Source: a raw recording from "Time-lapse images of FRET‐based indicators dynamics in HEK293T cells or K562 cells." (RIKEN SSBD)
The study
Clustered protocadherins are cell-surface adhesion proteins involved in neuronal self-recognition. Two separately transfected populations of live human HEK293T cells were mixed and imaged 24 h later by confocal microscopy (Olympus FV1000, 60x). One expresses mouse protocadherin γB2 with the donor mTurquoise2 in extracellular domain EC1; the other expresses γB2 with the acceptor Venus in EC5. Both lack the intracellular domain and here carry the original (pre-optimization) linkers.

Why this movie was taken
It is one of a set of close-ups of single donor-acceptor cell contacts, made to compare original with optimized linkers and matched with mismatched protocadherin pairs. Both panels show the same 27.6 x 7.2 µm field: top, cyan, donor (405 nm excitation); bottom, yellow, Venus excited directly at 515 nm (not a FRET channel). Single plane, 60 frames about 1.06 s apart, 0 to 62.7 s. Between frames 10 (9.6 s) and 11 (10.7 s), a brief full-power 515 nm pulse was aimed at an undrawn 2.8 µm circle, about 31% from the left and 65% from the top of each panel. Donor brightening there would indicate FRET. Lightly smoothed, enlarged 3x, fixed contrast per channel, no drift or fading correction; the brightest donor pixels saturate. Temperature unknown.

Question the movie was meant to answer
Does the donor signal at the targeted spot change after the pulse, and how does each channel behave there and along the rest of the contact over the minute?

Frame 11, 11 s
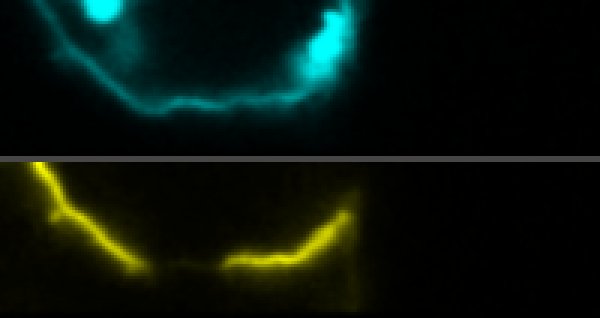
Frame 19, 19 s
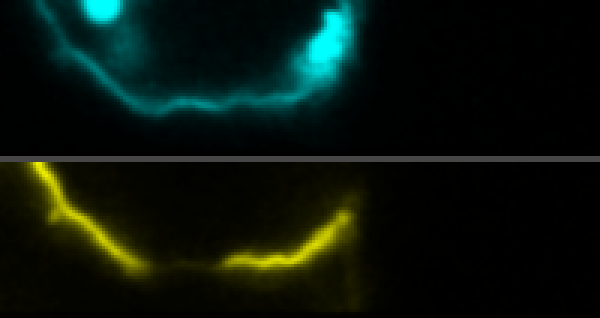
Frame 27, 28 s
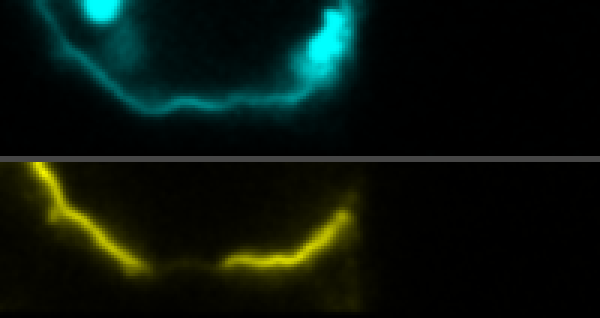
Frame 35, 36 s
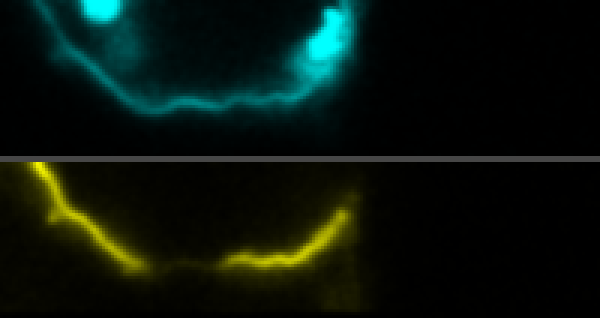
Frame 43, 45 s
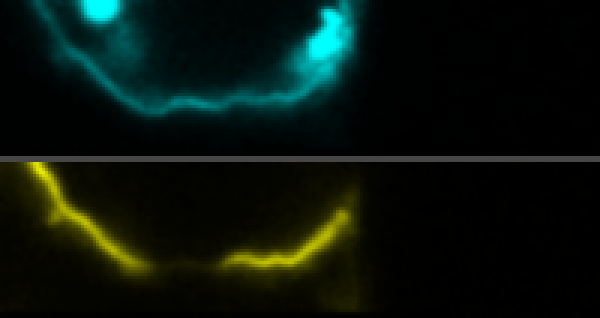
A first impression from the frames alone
Acceptor-side γB2 is nearly immobile along the contact without its intracellular domain. The frames show a Venus-γB2 gap of about 3 µm whose width and edges barely change for 52 s, with only a faint thread across it. Earlier notes put diffusion at no more than about 0.002 µm²/s, far below a typical freely diffusing membrane protein. The cytoplasmic tail is missing, so tail-based anchoring cannot explain this. Inference: trans binding, cis packing into a lattice, or both hold the molecules. Crowding or a cell-wide effect on membrane mobility is not excluded.

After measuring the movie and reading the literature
Tailless protocadherin barely moves within cell contacts
In six of six bleached contacts between cells, an adhesion protein stripped of its inner tail barely spread back into the bleached gap over about 50 seconds, but what holds it there was not tested.

First, what could not be tested. No movie in the set bleaches free membrane, a mismatched contact, a binding mutant or another membrane protein, and temperature is unknown. The cause of the immobility is therefore inferred.

What is seen: in 6 of 6 bleached contacts, Venus-gammaB2 without its tail hardly returned in about 50 s. In this movie the gap was 3.73 µm wide at first and 3.81 µm at the end, and its centre went from 0.118 to 0.160 of the flank, mostly within seconds. With haze subtracted, 2.4% of the bleached signal returned here and 0.9-6.5% in the others. Gaps made to spread artificially were recognised at D = 0.002-0.1 µm2/s.

How slow is less certain. Profile fits give 0.0000-0.0009 µm2/s, but they allow a free offset. The raw centre level puts 4 of 6 movies below 0.005 and 6 of 6 below 0.02; this movie sits near 0.002. Some measurements go the other way: single-edge slopes reach 0.0022, two movies have a significant late rise, and drift reached 0.8 µm in one. A fast pool of up to about 10-15% may be hidden.

The donor rose at the spot in 6 of 6, by the amounts the authors publish, so bleached molecules were facing bound partners. It stayed within 3% in four; in two it fell along with the flanks. This does not show that donors are fixed.

Since the tail is deleted, gammaB2's own tail cannot be the anchor. My preferred cause is extracellular binding, in trans and cis. The support comes from other work: gammaB4 without its intracellular domain forms an ordered array at HEK293 contacts; LI-cadherin in HEK293 contacts diffuses at 0.124 µm2/s, a speed that would have nearly closed these gaps; and tailless E-cadherin recovers like a non-binding mutant. Trans binding alone, general slowing at the contact, or light damage remain open. Since full-length gammaB4 lacked the regular array, removing the tail may itself promote rigidity, so this should not be carried over to native gammaB2.

The source paper plots Venus over time in Fig. 2d, by its caption, and uses it for FRET efficiency only in the text read. The nearest paper, PMC11830823, has the static array; what is left as new is a live mobility limit for gammaB2 in six contacts. My searches of open titles and abstracts found no protocadherin FRAP study, which is not proof that none exists. Decisive test: bleach free membrane and a cis-interface mutant in the same cells and follow them for many minutes.

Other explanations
1) Trans binding alone, without cis lattice: about 20%. Paired molecules spanning two membranes may be slow; LI-cadherin binds in trans and stays mobile, but has other kinetics. 2) Crowding, membrane corrals or low temperature slowing everything at these contacts: about 15%. LI-cadherin in the same type of cell argues against a general HEK contact effect, but that is another study at its own temperature. 3) Light-induced crosslinking or other damage from the full-power pulse: about 5%; not testable here, every movie was pulsed alike. 4) Slow supply or measurement artefact (drift, fading, haze, clipping): about 5% for the main effect; bright contact borders the gap directly, and flank normalization and spread tests pass, but these errors do limit the value of D. 5) A fast pool lost before frame 11: compatible up to about 10-15%; the dimming beside the gap (0.78-0.85 at 2.5-3 µm in 6 of 6) could be this or light spill. The early few-percent rise could be such a pool, haze or Venus photoswitching.

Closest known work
Nearest: PMC11830823 (opened in passages). Same: clustered gamma protocadherin without ICD in HEK293 contacts, ordered array. Different: gammaB4, static EM; passage searches showed no FRAP. Left as new: a one-minute live-cell mobility limit for gammaB2-deltaICD in six contacts. PMC7857726 (opened in passages): Celsr1 at keratinocyte borders, mobile fraction 14.2%, 44.9% in a mutant thought to impair cis contacts; same kind of finding, other protein with tail. PMC3478510 (opened in passages): LI-cadherin in HEK293 contacts, 0.124 µm2/s; opposite result; cites E-cadherin at 0.0007. PMC4728362 (opened in passages): tailless E-cadherin is more mobile than wild type; opposite result. PMC8593154 (opened): source, same data, no mobility analysis found. PMC8901172 (opened in passages): binding specificity, no FRAP passage. PMC4660814, PMC10544333 (opened in passages): gamma-Pcdh tails, no FRAP passage. PMC3847041 (opened, no FRAP match).

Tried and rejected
Missing tests (free membrane, mismatched contacts, mutants, longer recovery) need other data; the listed movies hold none and the call budget was used up. Profiles without drift correction: in 190220_04 they gave an apparent 18% recovery and a donor ratio of 2.84, set aside because the cell moved up to 0.8 µm; with correction, 6.5%. First registration script failed, rerun in a check. Single-edge slopes ranged from -0.0011 to +0.0022 µm2/s: negative values are impossible for diffusion, so they show the error size; the largest, +0.0022 +- 0.0004 (Post 190222_09, right) and +0.0019 +- 0.0005 (Post 190220_08, left), go against a bound much tighter than 0.002. Haze as a mobile control: in Post 190220_08 it rose 0.52 to 0.77 while the haze-subtracted contact rose 0.086 to 0.116; what the haze is remains unknown. Steady donor as proof of donor immobility: rejected. Donor core/flank falls in the optimized movies (1.403 to 1.280, 1.494 to 1.345) fit flank donor rising as Venus fades, but local exchange is not excluded. A last search was refused.
Could display or excerpting cause it? These are single-plane close-ups, not projections. The 0.8 px smoothing and 3x enlargement are constant, so they blur the edges but cannot keep a gap open. My averages (bands of up to 5 px, 3-5 frames) passed the spread test. The brightest Venus is clipped at a few display pixels (117 of the enlarged frame 1), which could slightly understate flank fading. Movement outside the plane and the rest of the cell are unseen.

